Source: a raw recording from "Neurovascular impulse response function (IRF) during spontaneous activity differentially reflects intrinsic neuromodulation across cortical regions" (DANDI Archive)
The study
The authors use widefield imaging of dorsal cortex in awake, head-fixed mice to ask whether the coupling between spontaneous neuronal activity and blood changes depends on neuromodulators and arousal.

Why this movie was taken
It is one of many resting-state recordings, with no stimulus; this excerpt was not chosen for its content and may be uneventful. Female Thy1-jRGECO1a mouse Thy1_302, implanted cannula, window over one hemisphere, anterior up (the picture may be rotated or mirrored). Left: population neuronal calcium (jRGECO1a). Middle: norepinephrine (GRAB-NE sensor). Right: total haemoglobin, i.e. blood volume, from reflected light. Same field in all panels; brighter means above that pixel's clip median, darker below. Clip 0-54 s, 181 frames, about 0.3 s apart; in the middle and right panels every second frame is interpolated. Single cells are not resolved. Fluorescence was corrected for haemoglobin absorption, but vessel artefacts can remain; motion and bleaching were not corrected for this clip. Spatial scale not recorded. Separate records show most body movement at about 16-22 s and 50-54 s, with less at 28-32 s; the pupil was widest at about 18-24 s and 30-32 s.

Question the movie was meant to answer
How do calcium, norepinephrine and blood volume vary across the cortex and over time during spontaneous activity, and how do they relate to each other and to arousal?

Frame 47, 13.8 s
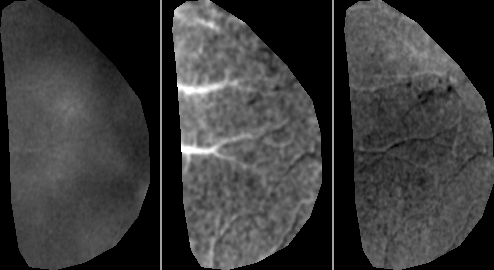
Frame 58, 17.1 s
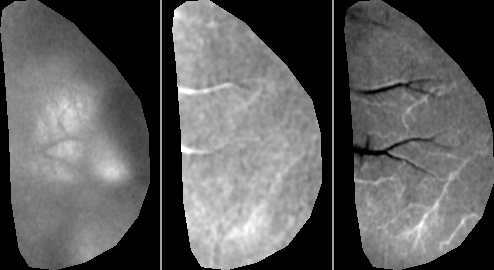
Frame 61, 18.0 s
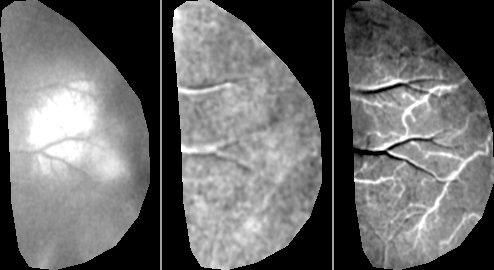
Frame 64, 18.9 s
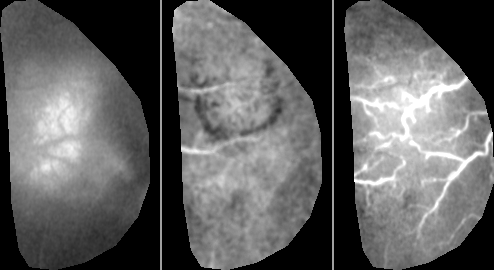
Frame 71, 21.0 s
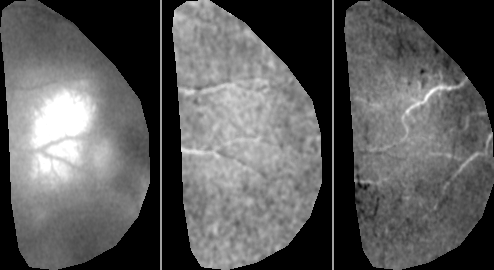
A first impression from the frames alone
Focal neuronal silence is followed by focal blood loss, so the blood-poor patch sits under a population that has already resumed firing. Frames: at 35.4 s anterolateral calcium shows a small well-bounded low spot while blood volume there is unremarkable. At 36.9 s the same spot is a diffuse blood-poor patch, although its calcium has become the brightest focus. The sequence looks similar at 10.8 s (local calcium low) and 12.3 s (blood-poor patch under a calcium focus). The site becomes relatively blood-rich about 1-1.5 s after the focus, according to the notes. Established: neurovascular coupling is delayed by about a second. Inference: local drops below ongoing activity withdraw dilation as locally as bursts add it. A same-time comparison would misread this as inverse coupling or an initial constriction. An instantaneous haemoglobin-correction error does not explain it easily, because calcium and blood are out of phase.

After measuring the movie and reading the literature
Blood dip lags a brief local activity lull
When a small patch of mouse cortex goes quiet relative to the rest of the cortex, its relative blood volume tends to be low about one second later (294 of 399 lulls), and in about a third of lulls the neurons are active again by then, as ordinary delayed coupling predicts.

The test the finding most needs, trough averages over the whole session with raw reflectance, could not be run on these clips. The short-clip version is mixed. In the main movie blood volume was low 0.9-1.8 s after 45 of 58 local calcium troughs, but it had fallen since the trough in only 34 (p 0.216), and the site-pooled average drop had p 0.075. Over five clips from three mice the low followed 294 of 399 troughs, and the whole sequence, blood low while calcium had recovered, occurred in 122.

The second named example is the clear one. An anterolateral patch drops below the rest of the hemisphere in calcium from 34.8 to 36.3 s. Relative blood volume there is +0.54 uM at 36.0 s and -0.84 at 37.2 s, when the site is the brightest calcium focus. The 36.0 s calcium map resembles the blood map one second later (r 0.62), not the simultaneous one (-0.16). A response function fitted without this episode predicts the relative dip, through below-mean calcium rather than undershoot. In the first example the patch lies beside the focus and was already blood-poor before the calcium dip, and the dip at the focus is not predicted.

Processing matters. The effect appears only relative to surrounding cortex: with no global removal, the dip gain has the wrong sign in 4 of 5 movies. Subtraction alone is not a sufficient account, because the gain is positive in 5 of 5 with a local annulus, with the global signal as a covariate, with real blood frames only, and with no recent calcium peak. Excerpting limits power, and the chosen window is one of the better-predicted (range of r 0.04 to 0.83). Interpolation affects the cited 12.3 and 36.9 s frames, but neighbouring real frames show the same. Crosstalk should be simultaneous and is not; vessel displacement halves the episode 2 dip without abolishing it.

What is seen is a delayed, local, relative association. Ordinary neurovascular coupling is the best explanation; withdrawn dilation is inferred, and 'silence' is too strong for a 3% population dip. No separate rule for dips is supported.

The nearest paper opened, PMC10592480, already describes lagged, linear calcium-HbT coupling in this mouse line; PMC13057424 covers negative responses to brief drops in driven activity. The source's abstract uses the same response functions, but its text was not found. The finding is largely real and ordinary.

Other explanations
1. Product of subtracting the hemisphere median (a relative low made by neighbours dilating). For: the effect is absent in unreferenced traces. Against: it survives a local annulus reference and covariate adjustment, and absolute HbT falls in episode 2. Not fully excluded; about 15% as the main cause.
2. Global or systemic blood dip. Against: local gain is gone by 60 px. About 5% for episode 2; more plausible for part of episode 1.
3. Haemoglobin-correction crosstalk. Predicts a same-time relation; focus r is -0.05 at zero lag. About 3%; uncorrected data unavailable.
4. Lateral vessel displacement. For: relief-like vessel edges at 10.8-11.4 s. Against: both dips remain after removing four vessel components (-0.56 at 12.0 s, -0.42 at 37.2 s, the latter halved). About 5% for episode 2, 10% for episode 1.
5. Undershoot after an earlier calcium peak. Against: -0.08 uM of the predicted dip; gain persists with no recent peak. About 5%.
6. Inverse coupling or initial constriction by the new focus. Against: relative HbT was already falling by 36.3 s while local calcium was negative, and the site became blood-rich 1-2 s after the focus. About 3%.
7. Vasomotion of similar period. Not excluded for single events; shift nulls argue against it for the pooled result.
8. Different gain for dips and bursts. Dip gain is larger in the main movie (0.518 vs 0.295), similar in one and smaller in three; with other references the two are close. Not supported.

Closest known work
Nearest: PMC10592480 (opened in passages). Awake Thy1-jRGECO1a mice, widefield calcium and HbT; uses a 1.5 s lag and calls the relation mathematically consistent with linear convolution by a gamma-shaped response. Same line, signals and rest state. The passages seen do not single out local dips; all that is left as new is the event-level illustration that a dip can lie under the next focus.
PMC13057424 (opened in passages): monkey area 3b; brief interruption of stimulation gives negative BOLD, smaller and slower than positive responses, correlated with multi-unit activity. Same idea for falls in activity; differs in species, BOLD and driven activity.
PMC6284571 (opened in passages): spontaneous calcium coactivations become spatially similar haemodynamic patterns; not about dips.
PMC4922613 (opened in passages): mouse visual haemodynamics split into global and local parts, which supports separating the shared signal; no simultaneous calcium in the passages read.
PMC11177117 (not opened): imaging method.
PMC12342811 (not opened): human firing decreases and fMRI deactivation, from its title and abstract opening.

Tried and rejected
Trough-triggered averages on raw traces: no dip beyond chance in any movie. Absolute traces without global removal: wrong-signed dip gain in 4 of 5 movies. Fall since the trough: not significant in the main movie or rec_16137820. A reproducible dip-versus-burst difference: sign varies. Same coordinates in the two other clips of this mouse: mean changes -0.06 and +0.02 uM, although lagged correlations reach 0.39 and 0.46. Named-site troughs in the main movie: HbT fell in 6 of 8, mean -0.33 uM. The 12.0 s focus dip and the absolute 35-39 s trace were not predicted from local calcium. Not available: whole session, uncorrected fluorescence, raw reflectance.

